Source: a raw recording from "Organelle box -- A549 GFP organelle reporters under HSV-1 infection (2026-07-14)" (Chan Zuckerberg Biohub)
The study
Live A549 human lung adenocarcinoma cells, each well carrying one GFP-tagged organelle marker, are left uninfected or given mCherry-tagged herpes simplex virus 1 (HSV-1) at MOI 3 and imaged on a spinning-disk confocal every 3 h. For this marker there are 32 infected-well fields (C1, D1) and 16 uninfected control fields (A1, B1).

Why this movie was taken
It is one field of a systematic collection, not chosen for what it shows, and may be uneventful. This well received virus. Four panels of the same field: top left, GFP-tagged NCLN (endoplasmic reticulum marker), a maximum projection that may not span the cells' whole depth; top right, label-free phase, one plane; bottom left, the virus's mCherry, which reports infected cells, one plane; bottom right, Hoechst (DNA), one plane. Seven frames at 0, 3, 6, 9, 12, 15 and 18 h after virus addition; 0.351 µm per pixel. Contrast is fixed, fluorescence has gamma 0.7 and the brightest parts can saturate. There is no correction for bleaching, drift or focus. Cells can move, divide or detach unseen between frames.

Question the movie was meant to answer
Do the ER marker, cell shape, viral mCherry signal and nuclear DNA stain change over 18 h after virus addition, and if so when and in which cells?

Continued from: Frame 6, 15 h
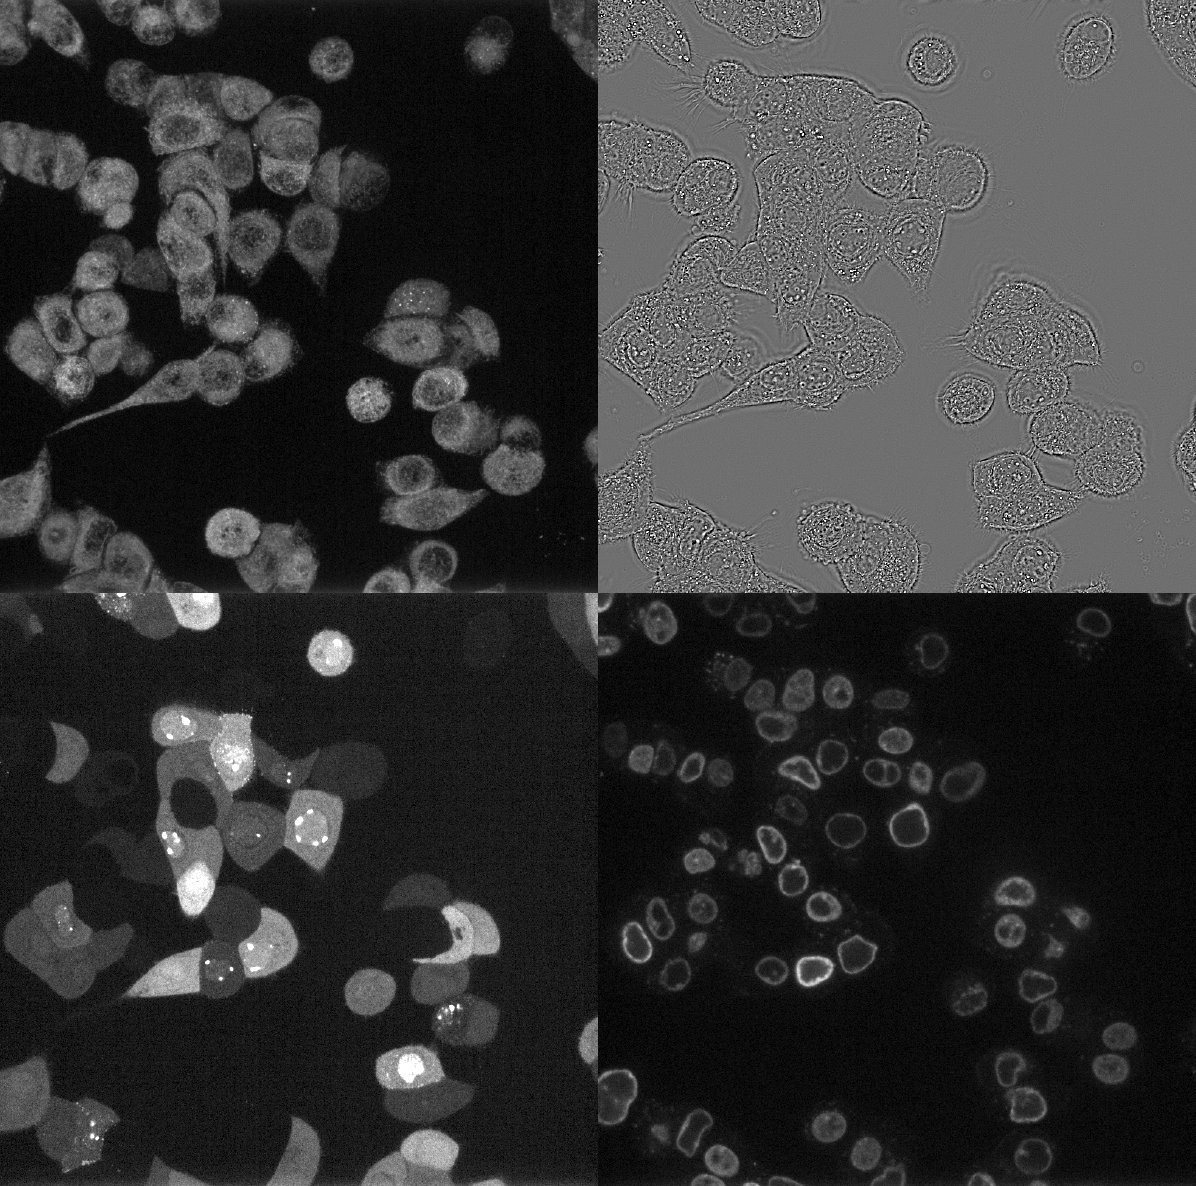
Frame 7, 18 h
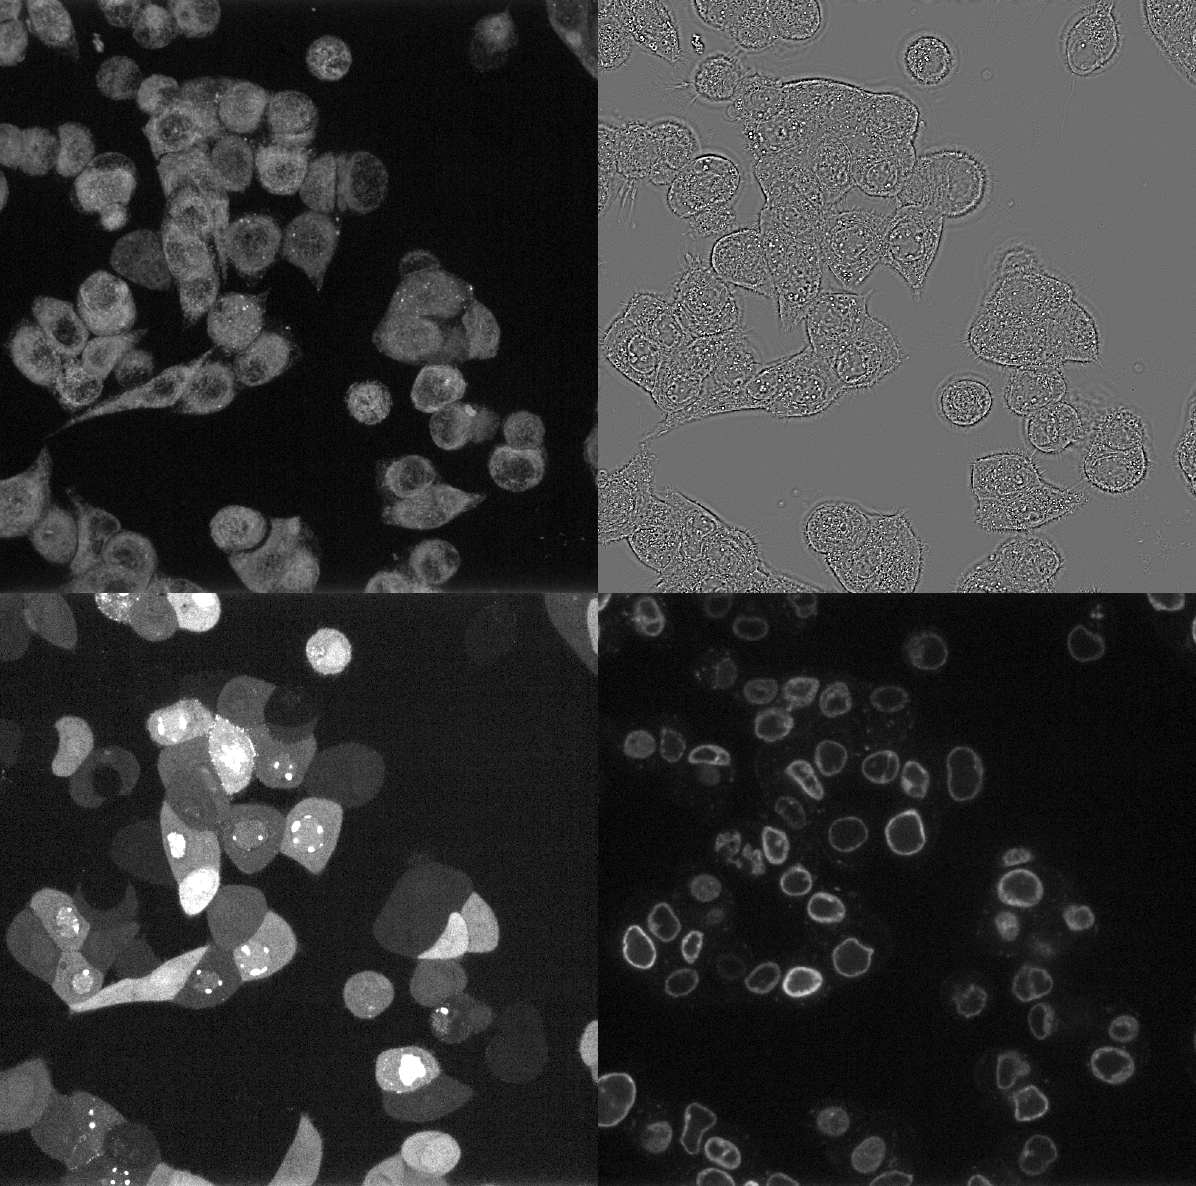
Infection reaches the holdouts. The main-island cell that stayed dark at 15 h is now mCherry-positive, as are cells at that island's top and the field margins. These late starters could be slow primary infections or, this late, spread from neighbours. In the small separate island, the dark cell's area and the dim cell above it now form one evenly dim expanse without a visible border and with two nuclei, as the bright crescent cell contracts to a wedge. Their NCLN edge has partly faded too, but it was equally unclear at 12 h, when only one of them was positive. Fusion is possible, but independent onset or overlap is not excluded.

Nuclear takeover continues: the angular cell keeps its ring of bodies under the rim, its neighbour gains more, and several bodies in another nucleus become one large mass, probably by growth or merging. More nuclei, including two textured at 15 h, now show thin Hoechst rims. The lobed Hoechst clusters persist within one NCLN-poor, still attached area.

Most cells remain attached, and the tailed cell stays stretched, so there is no mass lysis. NCLN remains cytoplasmic but has dimmed steadily since 0 h, to about 54% within cells. Uninfected wells dim only to about 70–85%, so bleaching explains part; reduced synthesis under HSV-1 host shutoff could add to it, as could the changed cell shape in a limited projection. NCLN's distribution still changes far less than the nucleus.

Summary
HSV-1 uses the nucleus to transcribe and copy its genome, and uses the host ER to make its glycoproteins. At 0 h, A549 cells are spread in cohesive islands, with textured nuclei and no mCherry. By 3 h the reporter is still absent, while cells migrate, many nuclei dim and two already look rim-like. By 6 h about five cells express mCherry, including those two; many cells round and gaps widen, whereas uninfected wells keep spreading. Hoechst rims are expected if growing replication compartments push chromatin against the envelope. About twenty cells are positive at 9 h and thirty or more at 12 h. The staggered onset probably reflects viral dose and cell state, with spread possible later. Small reporter spots appear in rim-like nuclei by 6–9 h; nuclear reporter then accumulates, and by 15–18 h some cells carry large bodies inside the chromatin rim. In one NCLN-poor area, Hoechst is in lobed clusters by 15 h. Late starters turn positive by 18 h. Most cells remain attached, so there is no mass lysis. NCLN stays cytoplasmic as the cells become compact around it.

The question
Largely answered. Viral mCherry clearly changes: absent at 0 and 3 h, first seen at 6 h, then rising in number and brightness to 18 h, unevenly between cells. Hoechst also clearly changes, from textured nuclei (0 h) to rims, in about a tenth of scored nuclei at 6 h and half or more by 15–18 h, mostly in positive cells; uninfected wells show almost none. Overall dimming is partly bleaching or dye loss, since uninfected wells dim too, though less. Cells retract and round, most sharply between 3 and 6 h and including cells still dark: cell cover falls from 66 to 38% over 18 h, while it rises in three uninfected fields, so a viral cause is likely. NCLN gathers around the nucleus in a few cells but shows no field-wide reorganization. It dims from the start, to about 54% by 18 h against about 70–85% in uninfected fields; bleaching explains part, and host shutoff or cell shape may explain the rest.

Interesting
1. Rounding precedes reporter. Three lower-cluster cells round by 6 h and turn positive by 9 h, and uninfected fields show no such retraction. Early viral proteins may weaken adhesion before mCherry is detectable. Sure that the field-wide retraction accompanies infection, moderately sure of the order, unsure of the mechanism. Compare UV-inactivated virus, and stain ICP4 and focal adhesions.

2. Reporter gathers in nuclear bodies, from small spots at 6–9 h to a ring beneath the chromatin rim in one cell at 15 and 18 h, while other bright cells stay diffuse. These could be capsid assembly sites or fusion-protein aggregates, as seen with some VP26 tags (PMC3432071). Sure of the bodies, unsure of their identity. Establish the mCherry fusion partner, stain capsid protein and ICP8, and use FRAP and electron microscopy.

3. In the small separate island, evenly dim mCherry spans a formerly dark cell and its neighbour at 18 h, but keeps a sharp border with the bright wedge-shaped cell. This could be local cell fusion, independent onset or overlap. Low confidence. Image faster with a membrane dye, or mix two cytoplasmic labels, and block gB.

